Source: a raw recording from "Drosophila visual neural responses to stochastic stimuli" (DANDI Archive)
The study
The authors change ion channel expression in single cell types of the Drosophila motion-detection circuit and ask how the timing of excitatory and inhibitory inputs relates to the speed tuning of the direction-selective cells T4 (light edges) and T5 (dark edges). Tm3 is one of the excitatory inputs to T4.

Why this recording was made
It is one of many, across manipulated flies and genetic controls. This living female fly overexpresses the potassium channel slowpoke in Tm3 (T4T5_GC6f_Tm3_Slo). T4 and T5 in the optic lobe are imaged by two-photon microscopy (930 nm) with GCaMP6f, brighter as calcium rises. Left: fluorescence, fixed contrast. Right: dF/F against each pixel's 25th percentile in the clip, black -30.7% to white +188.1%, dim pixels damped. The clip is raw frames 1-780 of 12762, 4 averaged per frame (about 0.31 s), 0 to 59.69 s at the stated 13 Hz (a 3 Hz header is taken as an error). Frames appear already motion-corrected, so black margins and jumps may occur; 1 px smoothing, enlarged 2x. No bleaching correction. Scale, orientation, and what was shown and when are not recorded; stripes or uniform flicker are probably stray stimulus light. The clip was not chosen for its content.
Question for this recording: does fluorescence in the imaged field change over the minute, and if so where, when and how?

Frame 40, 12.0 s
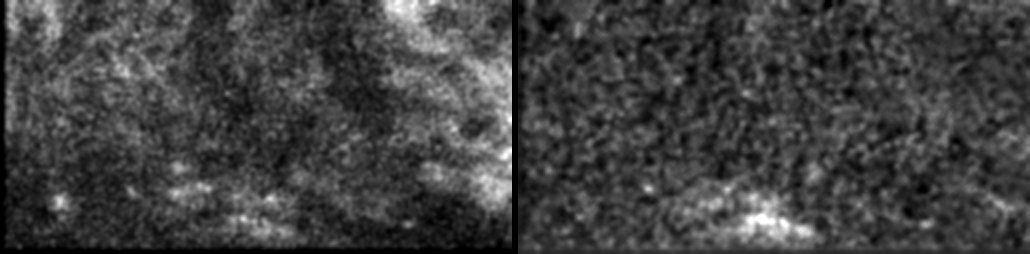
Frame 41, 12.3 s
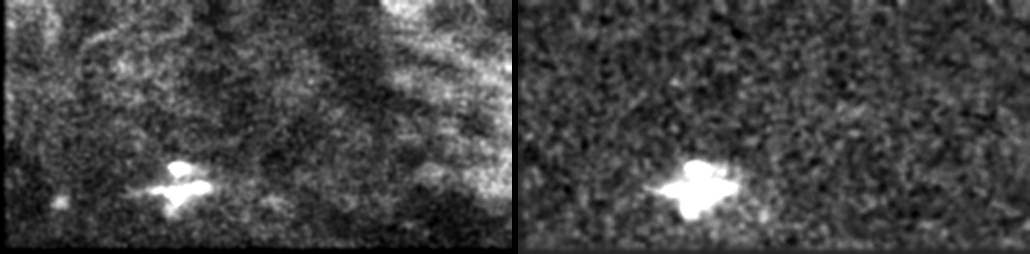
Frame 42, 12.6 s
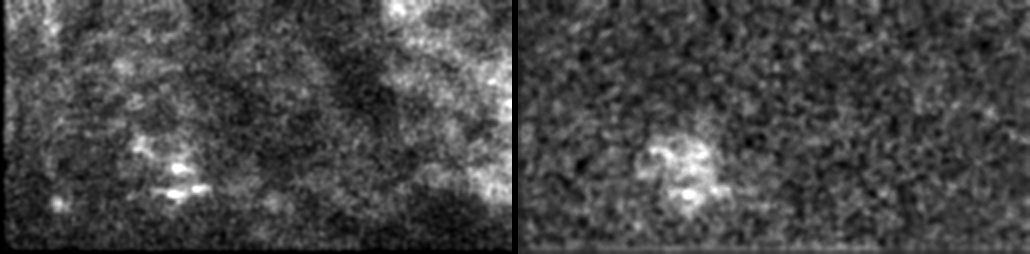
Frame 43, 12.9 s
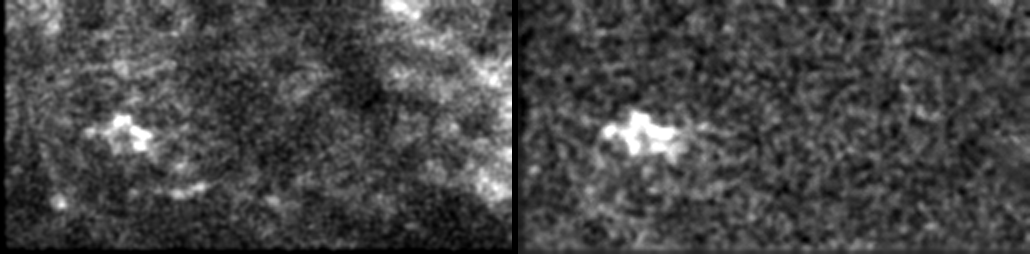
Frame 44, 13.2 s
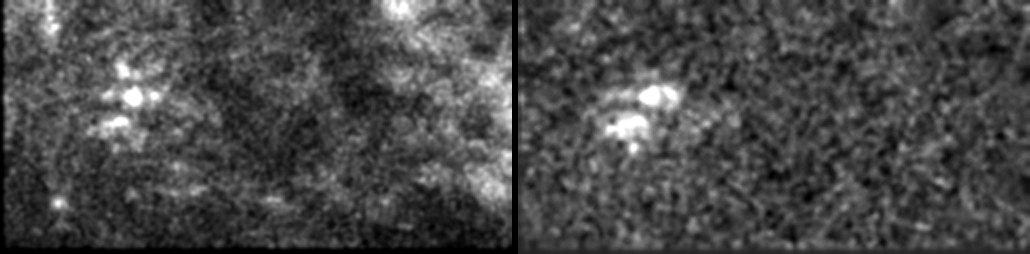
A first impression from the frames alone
Two opposed calcium sequences follow separate, roughly parallel curved paths that converge near the lower edge. Seen: from 11.7 to 14.2 s activity leaves the lower edge obliquely, then bends and runs straighter into the upper neuropil. From 32.9 to about 34.8 s activity runs back toward the lower edge on a path displaced toward the dense band. The two paths lie closest near the lower edge. The active zone stays compact and never forms a line across the neuropil. Inference: each path may be the cut edge of a thin curved retinotopic layer, so a long edge sweeping the visual field would appear as a spot running along a curve. The bend would then be anatomy, not a turn of the stimulus. From other work, T4/T5 terminals of opposite preference occupy adjacent lobula plate layers.

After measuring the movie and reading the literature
Opposite motion signals travel along neighbouring brain strips
In a fly's motion-vision centre, a patch of calcium activity ran up one curved strip and, about 20 seconds later, a second patch ran back down a neighbouring strip, as expected if each motion direction has its own map-like layer.

First, what could not be tested: the stimulus log is not stored, the clip holds one pass of each sequence, and the full 13 Hz recording was not available. Direction tuning and layer identity are therefore inferred.

What is seen is clear. From 11.7 to 14.2 s a patch of calcium activity climbs from the lower edge, obliquely and then more steeply; from 32.9 to 34.5 s another descends on a strip nearer the dense band. All 8 and all 6 centroids are in order (exact p = 0.00005 and 0.003). The order is also present in raw fluorescence, although a frame shuffle of the short second sequence can match it. The strips share almost no pixels (Jaccard 0.006), the second lies to the same side in 9 of 9 height bins, and image drift is at most 0.2 px. The first strip is not wholly silent to the other sequence's pixels: a 1.5 SD rise appears in the second strip during the first sweep.

Six flies, six active in both windows: a shared visual stimulus drives this. Reversed order holds in 5 of 6 flies, including three controls; it fails in other3. Preference maps show neighbouring strips of opposite preference in the same 5 of 6 by eye, but the row-offset test supports only 3 of 6 (main, other2, other5), since other4 and other6 contain several strip pairs. In four movies 14-19% of active pixels answer both windows similarly, from scatter, section thickness or true two-direction responses. The closing frames match the start of the first sweep after about 48 s in 5 of 6 movies, weakly in other5; recurrence of whole paths is untested.

The best reading is the first reader's: retinotopic T4/T5 terminal layers in section, with opposite directions in neighbouring layers. Separation by edge polarity or position is not excluded, because windows near 24 s and 46 s that drive other flies leave these strips nearly silent. Convergence near the lower edge rests on two centroids and is not repeated in other5. Averaging four frames and imaging one plane could shape speed and spot size, but not reverse the order.

Slowpoke in Tm3 is not the cause, since controls show the same. This organisation is published: the nearest paper I opened, PMC8769539, describes opposed adjacent layers and retinotopic tuning maps with the same indicator and terminals; PMC5047565 maps the four layers. The source paper was unreadable. Nothing beyond a clean example is left as new.

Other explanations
1) Drift, focus or display artefact: drift at most 0.2 px; order in the raw panel; same windows in 6 of 6 flies. 0.01.
2) Spontaneous wave: shared timing in 6 of 6 flies speaks against it. 0.01.
3) One non-directional retinotopic sheet swept both ways: for, 14-19% similar responders in four movies; against, 1.8% in main and 1.6% in other5 and clear strips in 5 of 6. 0.03.
4) Strips separated by edge polarity (T4 against T5), stimulus position or another parameter rather than direction: not excluded, because only one stimulus pair is compared and no log exists. For: windows A and B share order in other2, other4 and other6 (r 0.91, 0.70, 0.69) yet B drives only 80 px and D none in main. Against as the whole story: A and C have reversed order. 0.15.
5) Tm3>slo effect: a Mi1-driver control (other5) has the same two strips. 0.01.

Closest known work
NEAREST: PMC8769539 (Henning et al. 2022; passages opened). Same: GCaMP6f in T4/T5 terminals, lobula plate, moving ON and OFF edges, four layers, adjacent layers of opposite tuning, retinotopy. Differs: passages read give ROI tuning vectors, not frame-by-frame sweeps. Left as new: only an untuned illustration in these flies.
PMC5047565 (passages opened). Same: T4/T5 terminals in four adjacent layers activated by four directions. Differs: GCaMP5, gratings, maximum-response maps, no sweep timing.
PMC12488493 (passages opened). Same: T4 types project to LOP1-4 and columnar inputs preserve retinotopy. Differs: EM and electrophysiology.
PMC5582866, PMC6361130: abstracts in search only.
PMC9474608 (source): not openable.

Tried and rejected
Drift as the cause of displacement: rejected. Display scaling and baseline: order reproduced in the fluorescence panel; saturated pixels 0.6% and 0.03% in frames 41 and 110. Four-frame averaging (0.31 s) blurs and makes 18-67 px steps, but cannot reverse order or create strips; it can hide the true speed, and smoothing widens patches and overlap. A single plane cannot distinguish a spot from a cut line. The 60 s excerpt limits each sequence to one pass. Frame shuffle of per-pixel latency: A passes (95th percentile 0.62), C passes only narrowly (0.88, maximum 0.98, equal to the observed 0.98); the exact centroid test gives p = 0.003. Global convergence: not reproduced. Naming light or dark edges: not resolvable.

